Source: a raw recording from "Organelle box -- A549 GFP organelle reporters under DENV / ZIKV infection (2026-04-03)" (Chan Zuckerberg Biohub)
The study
Live A549 human lung adenocarcinoma cells, each well carrying one GFP-tagged organelle marker, were imaged in 3D every 6 hours on a spinning-disk confocal under four conditions: two uninfected replicate wells, dengue virus and Zika virus. Filming began a few hours after virus was added to the infected wells; no dose is given.

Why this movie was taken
It is one uninfected control field (well B2) from a collection comparing organelle reporters with and without infection. It was not chosen for what it shows. Left, GFP-tagged NCLN, a marker for endoplasmic reticulum, as a maximum projection that may not span the whole cell depth (gamma 0.7; the brightest parts can saturate). Right, the same field in label-free phase, one plane. 0.352 µm per pixel. Four frames, at 0, 6, 12 and 18 h after the first; cells can move, divide or detach unseen between them. No correction for bleaching, drift or focus was added; contrast is fixed across the movies with this marker. Predicted nucleus and membrane channels are not shown, and fields of one well may overlap.

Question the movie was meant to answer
Without virus, do the reporter's brightness and distribution, and the cells' number, shape and arrangement, change over 18 h, and if so how?

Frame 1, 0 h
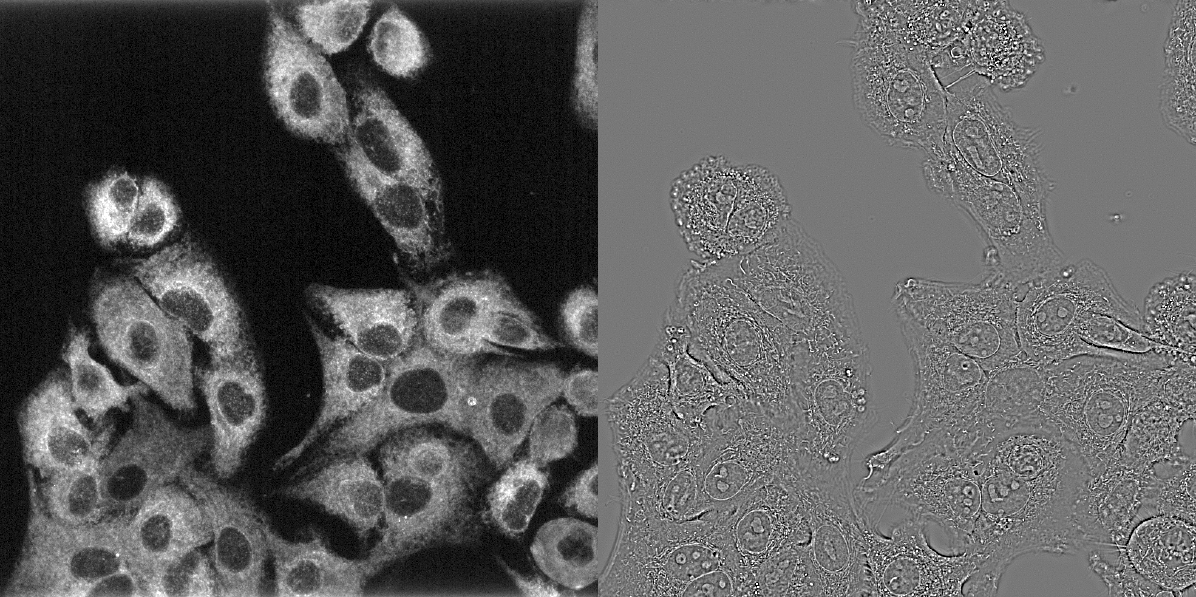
These A549 cells, a lung carcinoma line of epithelial origin, carry GFP on nicalin (NCLN), a membrane protein of the endoplasmic reticulum. From other work, nicalin pairs with NOMO and TMEM147 beside the Sec61 channel, where ribosomes insert proteins that cross the membrane several times [PMC7505659]. Dengue and Zika viruses make their polyprotein at this membrane and fold it into replication sites, so this uninfected well shows how much the ER changes through growth, movement and division alone.

The interphase ER looks intact and continuous. Nicalin fills the cytoplasm as a fine mesh, densest around the nucleus, and outlines many nuclei because the outer nuclear membrane is part of the ER. It thins toward the spread margins, so cells reach further than nicalin shows. Neighbours differ in brightness, probably through both cell thickness and reporter level; one spread cell in the left island is markedly dim.

The culture is already cycling. At the lower right edge of the field one cell has rounded up, with a sharp phase rim, retraction fibres and smooth nicalin around an irregular dark centre without a nuclear outline, probably a mitotic cell whose chromosomes exclude ER.

The other cells form flat islands with open substrate between them. Thin, ER-poor lamellae already join two islands at the base of the lower gap, where one cell extends a narrow tail, either a retracting rear or an exploring process. Above the left island, two compact, bright cells meet at a straight seam. They could be recent daughters, but other compact cells also have this beaded edge in phase, so blebbing or poor attachment remains possible.

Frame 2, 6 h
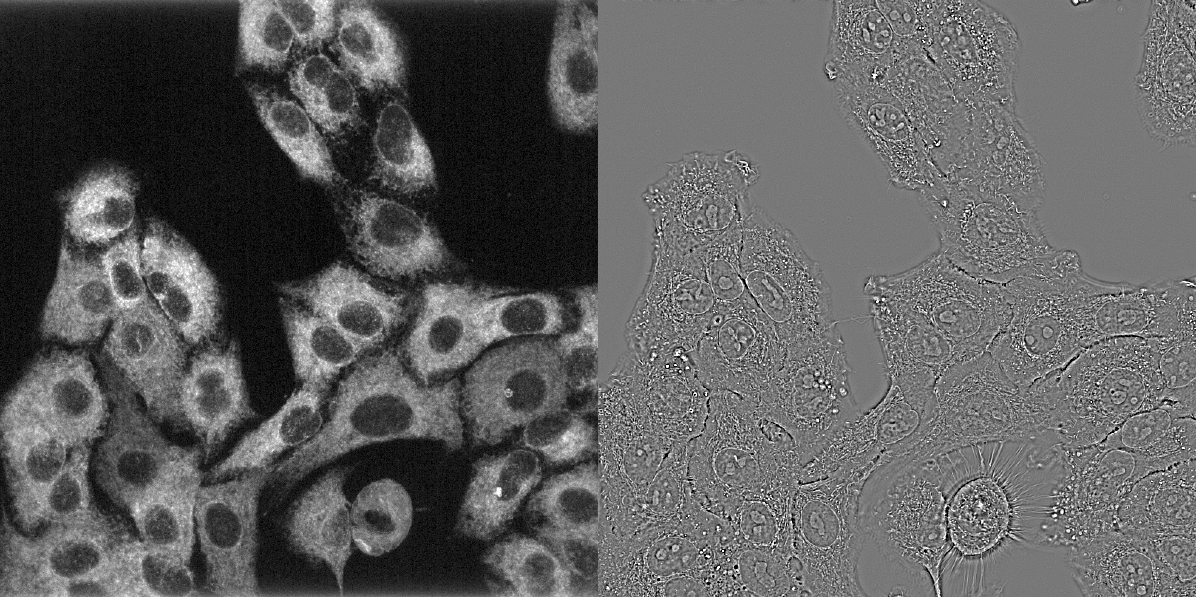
The uninfected cells keep crawling and cycling while the interphase ER holds its normal layout. The rounded cell at the right edge has gone and flat interphase cells lie at its site, so it probably divided and respread. In the lower gap another cell has now rounded up for mitosis: phase shows retraction fibres radiating from it, still anchored to the substrate, and nicalin surrounds a dark central bar, probably chromosomes aligned at metaphase. From other work, the whole spindle region is kept largely free of ER [PMC9066052]. A neighbour remains pressed against it.

The two islands, joined at 0 h only through thin lamellae, are now bridged by the body of an elongated cell lying where the tail was, so that tail may have been an advancing process. Around the mitotic cell, substrate that flat cells covered at 0 h lies exposed, because the cell has pulled in its margins. The upper strand holds more nuclei, through division or arrival from outside the field. The compact pair's site is now occupied by flatter cells with a less beaded edge. That fits spreading after division, though identities are uncertain across 6 h.

Nicalin over the cells is only about 6% dimmer. Thin margins show a lacy network, and one nucleus contains a bright line, probably a nuclear envelope fold. Some nuclei are notched or lobed, so such shapes arise without virus.

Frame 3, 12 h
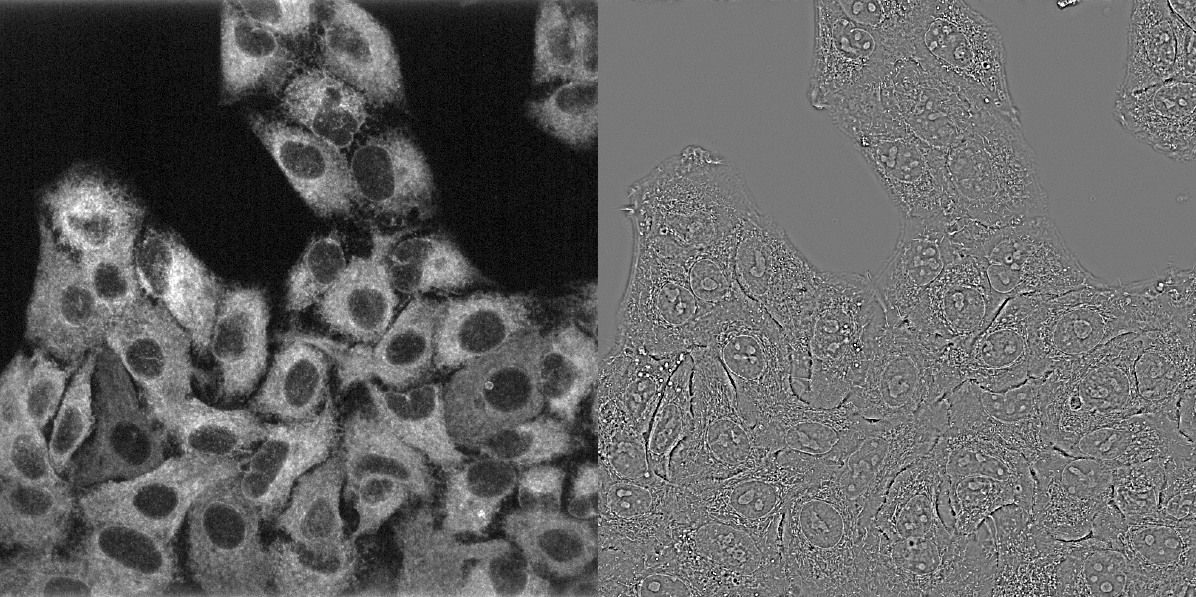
The uninfected cells have closed the lower gap, turning the loosely joined islands into a nearly continuous sheet, while a narrower bay stays open above. Crawling and spreading probably did most of this, with division adding cells. The mitotic cell and its retraction fibres are gone and flat interphase cells cover its site. It probably divided and its daughters respread, but I cannot identify them after 6 h. No rounded mitotic cell is now evident.

Crowding reshapes the cells: several are narrower, and in the filled gap one crescent-shaped nucleus curves around a smaller one. No clear cell border runs between the two, so they could belong to overlapping cells or to one cell with two nuclei. Other nuclei are deeply notched or two-lobed, with nicalin tracing the indentations, extending the evidence that such shapes arise without virus.

The ER keeps its mesh and perinuclear layout, and nicalin over the cells is about 8% below its 0 h level. Phase shows cells spanning some nicalin-dark strips, so these are probably thin, ER-poor margins rather than bare substrate. One cell in the left island is dim, at less than half the signal of a bright neighbour, as a dim cell there was at 0 and 6 h, which argues for stable differences in reporter level.

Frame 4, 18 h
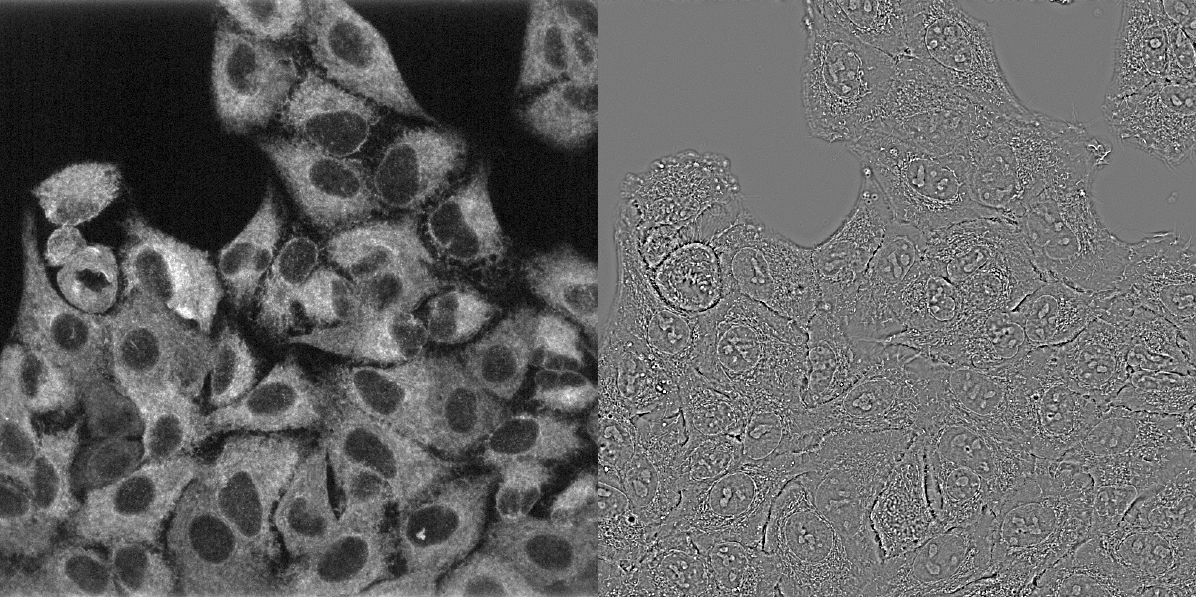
Without virus, the A549 cells keep cycling and packing together while the ER holds its normal plan. Near the tip of the left island, another cell has rounded up for mitosis, about 21 µm across: phase shows a sharp circular edge with retraction fibres, and nicalin rings an irregular dark centre, probably condensed chromosomes and spindle that exclude ER membrane. A nicalin-rimmed sphere about 14 µm wide is wedged beside it, large for a bleb; it could be a cell fragment or part of a small rounded cell. The tip cell has drawn in, with a beaded edge again, so this compact shape can also arise by retraction.

Where one dim cell lay in the left island, two equally dim cells now meet at a narrow seam, each with its own nucleus. The dim cell probably divided and its daughters inherited its low reporter level, though the division itself was not seen.

The sheet has pushed further into the right-hand gap, and the upper bay has shrunk but persists between concave margins and pointed cells, a shape that suggests tension along the free edge. In the crowded centre, several nuclei sit against one side of the cell with ER massed opposite, and one envelope folds inward.

Nicalin over the cells is about 12% below its 0 h level. Over 18 h, cell shape and arrangement changed far more than the ER's mesh and perinuclear layout.

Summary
Nicalin is a membrane protein of the ER that, from other work, helps insert multi-pass proteins near Sec61 [PMC7505659]. Here it marks an ER mesh that fills the cytoplasm, outlines nuclei and thins toward spread margins. At 0 h, uninfected A549 cells formed islands with open substrate between them, two of them already joined by thin ER-poor lamellae; a probable mitotic cell lay at the right edge, and a compact pair may have been recent daughters. By 6 h flat cells occupied both sites, an elongated cell bridged the islands, and another cell with retraction fibres was in probable metaphase, its chromosomes excluding ER membrane. By 12 h the lower gap had closed into a nearly continuous sheet, probably by crawling and spreading with help from division, and crowded cells had narrowed, with notched or curved nuclei. By 18 h another cell had rounded up, probably for mitosis, one dim cell had been replaced by two dim neighbours, and the sheet had extended into the right-hand gap, while the upper bay narrowed but stayed open. The interphase ER kept its layout throughout.

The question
Partly answered. Nicalin's mesh and perinuclear distribution stayed similar, apart from rearrangement in mitotic cells (0, 6 and 18 h) and ER massed to one side in some crowded cells (18 h). Mean nicalin signal over the cells fell slightly but steadily, by about 12% in 18 h, with similar declines in three other uninfected fields. Fine ER texture did not blur, so focus is an unlikely cause, but bleaching, cell flattening and lower reporter level cannot be separated; a fall of this size should not be read as a virus effect. Cell arrangement clearly changed: cells covered about 65, 70, 75 and 82% of the field at the four times, and visible nuclei rose from roughly 35 to 50. Probable mitoses in three of four frames show that division contributes, but it cannot be separated from migration across the field edges. With one field and 6 h gaps, the movie cannot give rates or represent the whole well.

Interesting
1. A dim cell lies in the left island at 0, 6 and 12 h, and at 18 h two dim cells, each with a nucleus, meet there at a seam. Reporter level is probably stable and passed to daughters. I am fairly confident of the persistence and moderately confident of the division, which was not seen. Frequent imaging with lineage tracking, then sorting dim cells and regrowing them, would test it.

2. A nicalin-positive ring about 3 µm across lies in a relatively dim cell on the right, several micrometres from the nucleus at 0 h and at the nuclear edge at 6 and 12 h. If it is one structure, its movement argues against a nuclear-envelope fold and for an ER whorl or an engulfed body. Irregular bright spots also appear in a neighbouring cell (6 and 12 h) and over another nucleus (18 h), so such bodies occur without virus. Z-stacks with lamin and lysosome markers, or correlative electron microscopy, would distinguish these.

3. Nuclei in crowded cells are notched or pushed aside, with ER opposite. Crowding or cytoskeletal force may deform them, though lobed nuclei at 6 h suggest some variation intrinsic to this cancer line. Confidence is moderate for the shapes and low for the cause. Comparing plating densities and inhibiting myosin would test it.

